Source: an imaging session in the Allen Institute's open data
# A motor cortex neuron that earns water also fires when the mouse is about to lick

In this session one neuron in a mouse's motor cortex was wired to a water spout, so that its activity pulled the spout toward the mouth. The neuron did the job from the first trial and never became more active. Its most revealing bursts came between trials, when the spout stood still and there was nothing to earn. It fired just before the first lick of a new bout, nearly as strongly as it did before a reward.

Water silenced it. A different cell took over during drinking while most of the others dimmed. The cells that usually burst with the conditioned neuron came and went over tens of seconds, and it kept earning water without them. The interface seems to have tapped a signal tied to starting an action, carried by a group of cells whose membership keeps changing.

## The circuit and the task

Layer 2/3 of motor cortex is a network of interconnected excitatory neurons that combines sensory and thalamic input and drives the deeper output layers. A brain-computer interface lets an experimenter decide which of these cells matters. Daie and colleagues (bioRxiv, 2026) found that mice in this task typically raise the activity of the chosen cell, the conditioned neuron, within tens of trials, while most neighbours change little.

Here 23 hand-picked cells were imaged about 19 times a second, 125 µm deep in the primary motor cortex of a seven-month-old female mouse. Her excitatory neurons made the calcium indicator jGCaMP8s. Nearly four minutes of rest preceded 27 minutes of task. How much training she had already received is not recorded.

On each of 131 trials the spout withdrew and a tone sounded. The conditioned neuron then had 10 seconds to bring the spout 6 mm forward, in 11 steps whose rate rose with its brightness. A lick at the arrived spout released water. The neuron's threshold stayed fixed throughout. Unusually, each trial was also followed by a pulse of random length, logged as blue light. The next trial could not begin until the neuron had stayed below threshold for half a second, a rule that delayed 58 trials.

Activity is given as a percentage of each cell's baseline fluorescence. A burst means a rise of at least 50% of baseline within a quarter of a second, and probably reflects several spikes. All measurements come from this one session.

## The neuron was good enough from the start

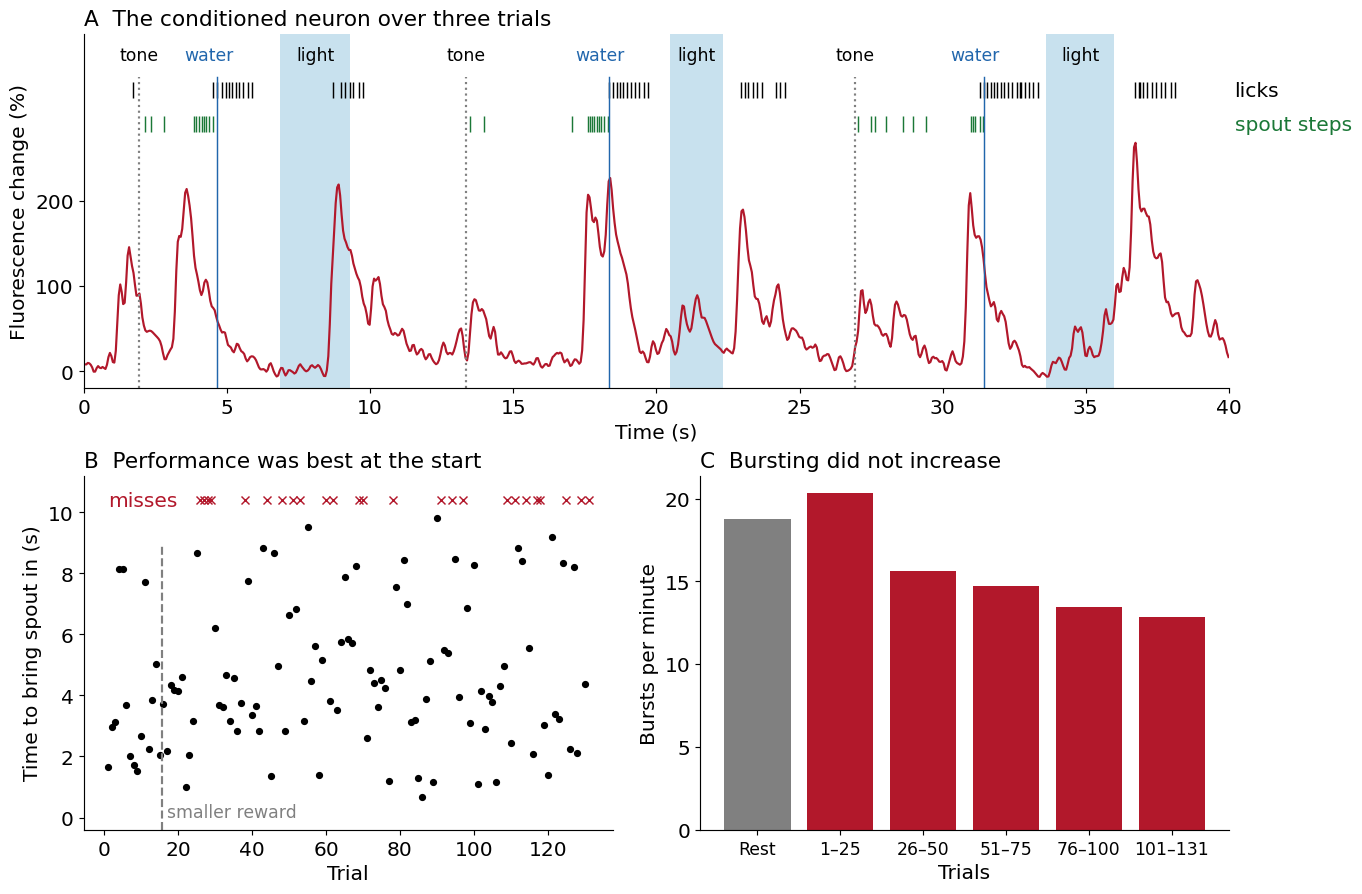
The conditioned neuron earned water on 106 of 131 trials (81%). It succeeded on all of the first 25 and on 81 of the remaining 106. The median time to bring the spout in, counting misses as 10 seconds, lengthened from 3.1 to 5.3 seconds between those two periods, with no further trend after the early drop.

The neuron burst 19 times a minute at rest, 20 times a minute in the first 25 trials and 13 times a minute in the last 31. The bursts kept roughly their size, peaking at a median of 141% above baseline in the first 25 trials and 130% afterwards. The cell's baseline brightness was the same at the end of the task as at the start, so fading of the indicator does not explain the decline.

Resting activity alone would have won most trials. Played through a model of the spout that reproduces 98% of the real outcomes, it succeeds about 83% of the time. That falls to 64–70% after allowing for the cell's baseline being 14% dimmer in the task than at rest. Task activity started at random moments succeeds 69% of the time. The neuron's modest advantage in real trials therefore came from when it fired.

The neuron burst at the start of 44 of 130 trials, where its average rate predicts about 13. The tone and the withdrawing spout came together, so either could be the trigger. Such bursts grew from 9 of 43 trials in the first third of the session to 20 of 43 in the last third, but this need not be learning. They were half as likely when the mouse had just been licking, as she had before 26 of the early trials and only 9 of the late ones. With that allowed for, the trend was uncertain (p about 0.1), and trials with such a burst were not reliably faster.

A plausible explanation for the lack of improvement is that an already active cell left little to learn while thirst waned. Licks per rewarded trial fell from a median of 33 to 20. The water valve's opening time was also cut by a quarter at trial 16, ten trials before the first miss. This session cannot separate the smaller reward from satiety, fatigue or an effect of the light pulse, which followed every trial.

## Its bursts announce a new bout of licking

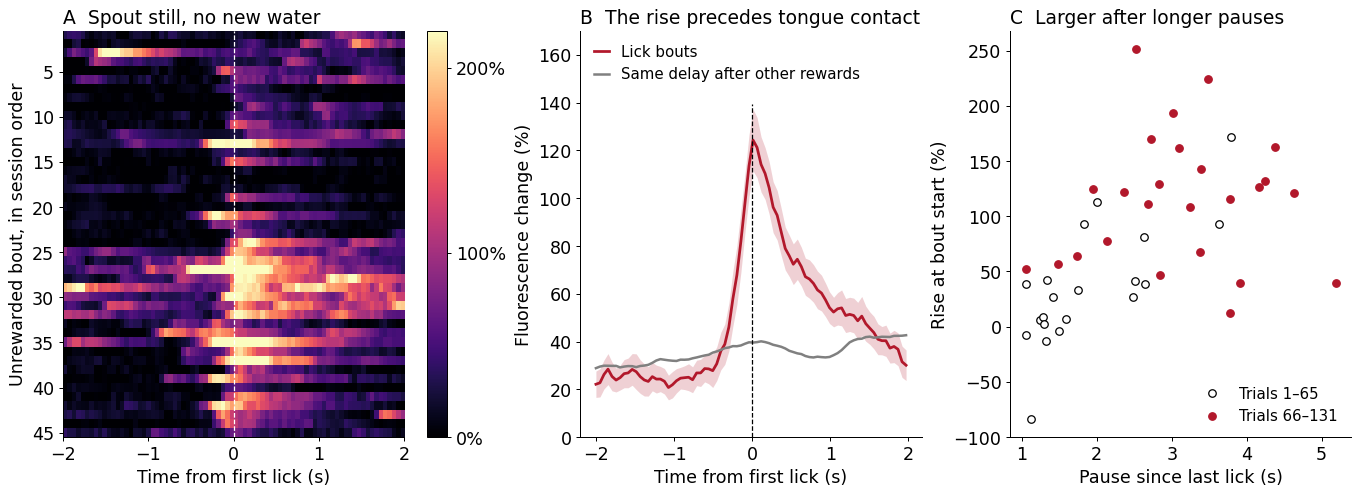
A burst before reward says little by itself, because the apparatus guarantees one. The intervals between trials give an independent test. After a reward the spout stayed within reach, and on 45 occasions the mouse paused for more than a second and then began a new bout of licking. No new water came, and the spout had not stepped for at least two seconds.

The conditioned neuron burst in the second before 32 of these 45 bouts (71%). At the same delays after other rewards it did so 27% of the time (p < 0.001). Its rise came a median of 0.16 seconds before the tongue touched the spout. Individual peaks reached a median of 144% above baseline, against 184% before water. The relation also held in reverse. Of 46 between-trial bursts that came while the mouse was not licking, 83% were followed by a lick within a second, compared with 41% of matched moments.

Most of the bouts, 34 of 45, began within a few seconds of the light going off, but that event alone did not drive the cell. On rewarded trials when no licking followed light-off, it burst only 3 times in 45. Movement of the brain is also an unlikely source. The image shifted by only about a micrometre at these bouts. The conditioned neuron rose by 79% of baseline around the first lick, while no other cell rose by more than 23%.

The neuron cared most about fresh starts. It burst before 25 of 28 bouts that followed a pause longer than two seconds, but before only 7 of 17 that followed shorter pauses. The link also looked far stronger late in the session, with bursts before 24 of 25 bouts in the second half and 8 of 20 in the first. That could be learning. However, the late pauses were twice as long, and with pause length taken into account the trend over time was marginal (rank correlation 0.27, p = 0.07).

The probable mechanism is that this cell receives part of the drive that launches an approach to the spout, perhaps a movement of the jaw, head or forelimbs. Activity that marks the start of lick bouts is known elsewhere in the motor system: cerebellar Purkinje cells ramp up before them (eLife, 2022, 11:e71464). One guess is that the mouse moved the spout by repeatedly getting ready to lick it. The reverse is also possible, that a rewarded burst had come to prompt licking. The lead is too short to show that the cell fires before movement begins, since the tongue needs time to reach the spout. Only about a quarter of its task bursts came with the spout in reach, where licks could be detected. The cell also burst freely at rest, so it may serve more than one action.

## Water silences it and a second cell takes over

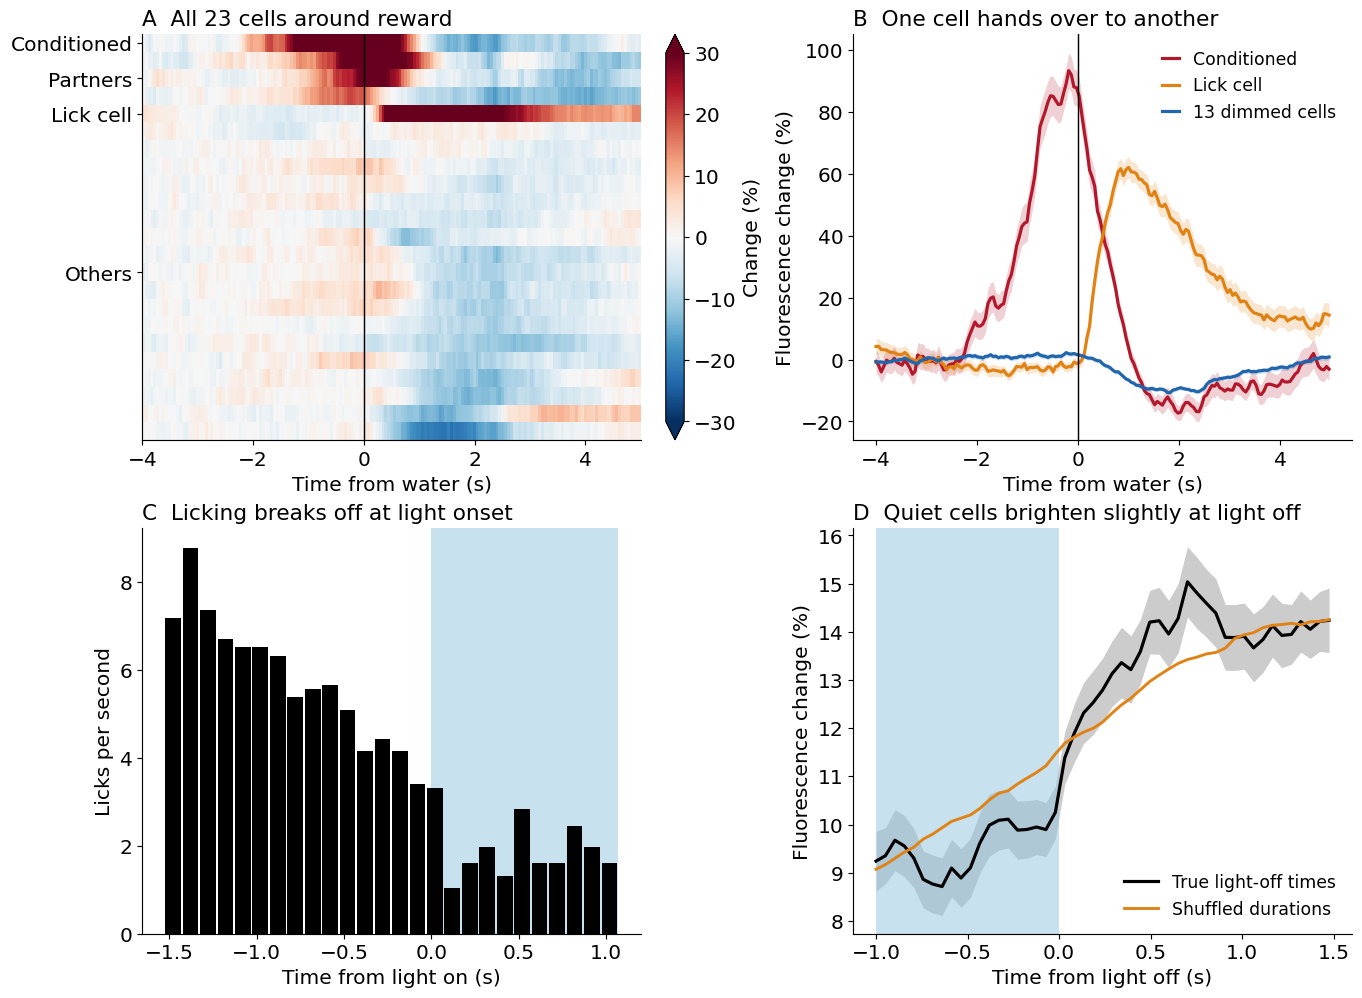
Across 106 rewards the conditioned neuron produced 92 bursts in the second before water and none in the second after it. Its average rate predicts 27. Only seven came in the following second, although the tongue was working at up to eight licks a second. The cell is thus tied to beginning a bout and not to each lick. Nor was it simply spent, because large bursts away from reward were followed by another at the same delay 24% of the time. It also burst in the first second or so of 9 of the 45 unrewarded bouts.

One other cell did the opposite (panels A and B, which show change from the level a few seconds before water). This lick cell was flat while the spout approached, rose after the first contact and peaked one second later. It responded to 94 of the 106 rewards and was active for only 2% of the rest period. It stayed active for longer when the mouse licked for longer, so its activity over four seconds followed the number of licks (rank correlation 0.59), although its initial peak did not. It rose by 59% of baseline in rewarded bouts and by 21% in unrewarded ones. Those were only about half as long, but a twofold gap remained between bouts with similar numbers of early licks.

The last two rewards provided a small accidental test, because the valve's opening time was raised from 0.15 to 0.4 seconds. The mouse licked 60 and 43 times, against a median of about 14 for the previous ten rewards. The lick cell gave two of its four largest responses of the session, mainly by staying active for longer. It probably follows ingestion, through sensation from the mouth or the motor pattern of lapping and swallowing.

Meanwhile 13 of the 22 unconditioned cells dimmed reliably one to two seconds after water, by a median of 7% of baseline and at most 21%. The pattern across cells was nearly identical on alternate rewards (correlation 0.97). Brain motion may add to it but does not account for it. The dimming averaged 8% on the third of rewards with the least displacement and 11% on the third with six times as much.

Some of this dimming probably belongs to the neuropil, the mesh of axons and dendrites whose glow mixes with each cell's signal. The safe conclusion is that the sampled tissue becomes quieter during drinking. Local inhibition could do this, and so could the withdrawal of the input that drove the approach, as rhythmic licking is handed to brainstem circuits.

## The light pulse interrupts licking

The light command began about 2.2 seconds after water, or at the end of a failed trial, and lasted 1.1 to 4.3 seconds. The protocol calls it photostimulation, but its target and power are not recorded. The mouse's genotype includes no light-sensitive channel, although the surgical record lists an injection of unnamed material.

The mouse appears to have noticed it (panel C above). When she was licking at onset, she broke off within about a tenth of a second on 43 of 61 trials (70%), sometimes for only a lick or two. Equivalent breaks occurred 24% of the time both 0.3 seconds earlier and 0.6 seconds later. The interruption persisted through the session, at 77% in the first third and 63% afterwards. Onset came at a nearly fixed delay after water, so anticipation cannot be excluded, but the abruptness suggests a sensory reaction.

The cortical signal changed very little. Fourteen mostly quiet cells dipped briefly at onset, by an average of 2% of baseline after rewards and 4% after misses, when there was almost no licking to interrupt. At light-off they brightened by 1.8% more than they did when pulse lengths were shuffled between trials (panel D). Apart from its bursts when licking resumed, the conditioned neuron showed no reliable response, and pulse length did not predict how fast the next trial went (correlation 0.03).

Light used for optogenetics can reach the retina and alter behaviour (Danskin and colleagues, PLoS One, 2015). A startle or orienting response to a flash, or to a sound accompanying it, is the simplest reading here. The small fluorescence steps began within a frame or two of the command, fast enough that an instrumental effect remains possible. They are not evidence that the light controlled these cells directly.

## Its partners come and go

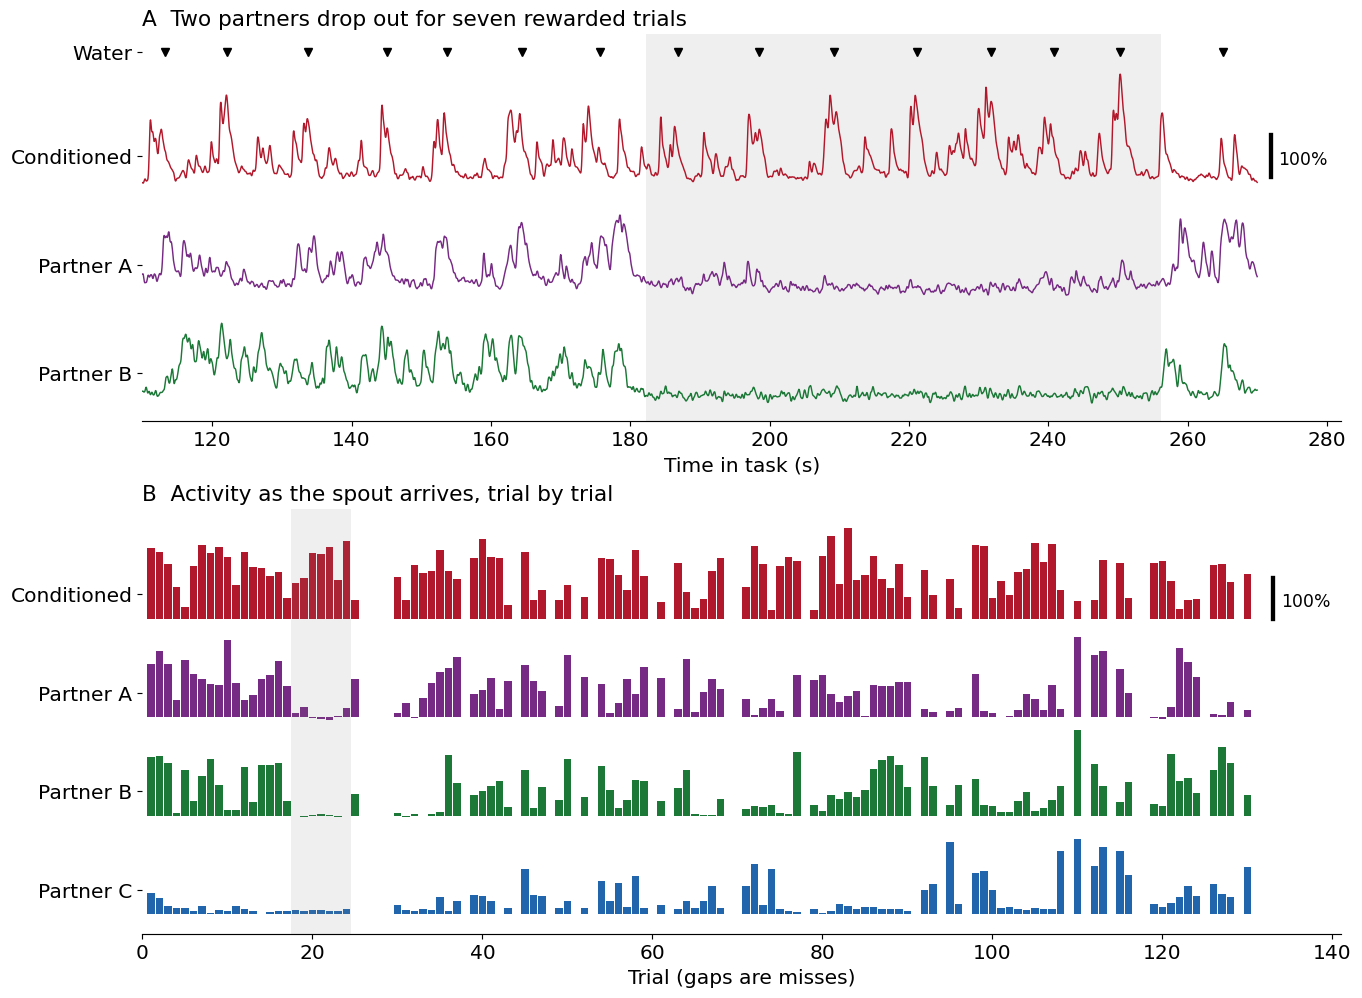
Fifteen of the other 22 cells brightened measurably with the conditioned neuron's bursts, but only three did so by more than 10% of baseline. These three partners, A, B and C, tracked its rapid fluctuations with correlations of 0.29 to 0.37, a level that a few cells with smaller responses also reached. The partners' correlations remained at 0.23 to 0.31 after removing the glow shared with quiet cells.

Yet none was a dependable companion. Partners A and B were active as the spout arrived on 70 and 68 of the 106 rewarded trials, and partner C on 40. All three took part on 22 trials, and none did on 17. The size of their responses was unrelated to that of the conditioned neuron (correlations from −0.12 to 0.03). It was instead related to their own response on the previous rewarded trial (0.37 to 0.52), so participation came in runs.

The clearest run covered trials 18 to 24, starting two trials after the reward was reduced. Partners A and B had averaged 102% and 87% above baseline at reward. They fell together to 7% and 1%, stayed low for about 74 seconds and then returned. The conditioned neuron went from 125% to 138% and won all seven trials. The brain's position barely changed, so the two cells had not drifted out of focus.

Partner C followed a slower course. It was the conditioned neuron's closest companion at rest, when it was active 19% of the time. It was active for only 1% of the first 25 trials, then for 26% of the last 31. It withdrew when the mouse was performing best and came back as the session wore on.

The conditioned neuron evidently does not need these particular cells in order to fire. More likely they all share a brief input, while slower influences set which cells can answer it. Changes in posture or arousal could do this. So could a switch between different movements that all happen to recruit the conditioned neuron.

## The state before the tone foreshadows the trial

These slow changes went with changes in performance. The activity of the 22 unconditioned cells in the three seconds before the tone predicted how long the coming trial would take, with a correlation of 0.35 on held-out trials (p < 0.01). The third of trials with the best forecast yielded 40 rewards in 43 attempts, and the third with the worst yielded 29 in 43. The three partners carried most of the forecast, which fell to 0.17 without them.

The prediction survived allowing for the conditioned neuron's own activity before the tone, the previous trial and time in the session (correlation 0.31). The previous outcome alone said almost nothing, since success followed 81% of rewards and 79% of misses.

The direction was unexpected. Activity in the conditioned neuron before the tone went with faster trials (rank correlation with duration −0.37), as a head start should. Activity in partners A and C went with slower trials (0.31 and 0.26), while partner B showed no reliable relation (−0.11). Cells that fire together within a second can therefore signal opposite prospects over longer periods.

Daie and colleagues found that learning-related changes in connectivity were concentrated in neurons active before the trial. The present result fits the idea that this period matters, but it does not show preparation or plasticity. A guess is that partners A and C are also driven by fidgeting or another competing activity, during which the conditioned neuron fires less. No pupil or body-movement measurements were available to test this, and no cell positions to ask whether the partners are its near neighbours.

## What this says about the circuit

This small sample of layer 2/3 divides the act of getting water into phases. One cell and a changing set of partners fire as the act begins, another cell fires while it is carried out, and much of the rest falls quiet. The spout was connected to a cell of the first kind, which was already active enough to succeed. In this session, an 81% success rate needed no growth in that cell's activity, and where licking could be observed, its bursts were closely tied to the start of a bout.

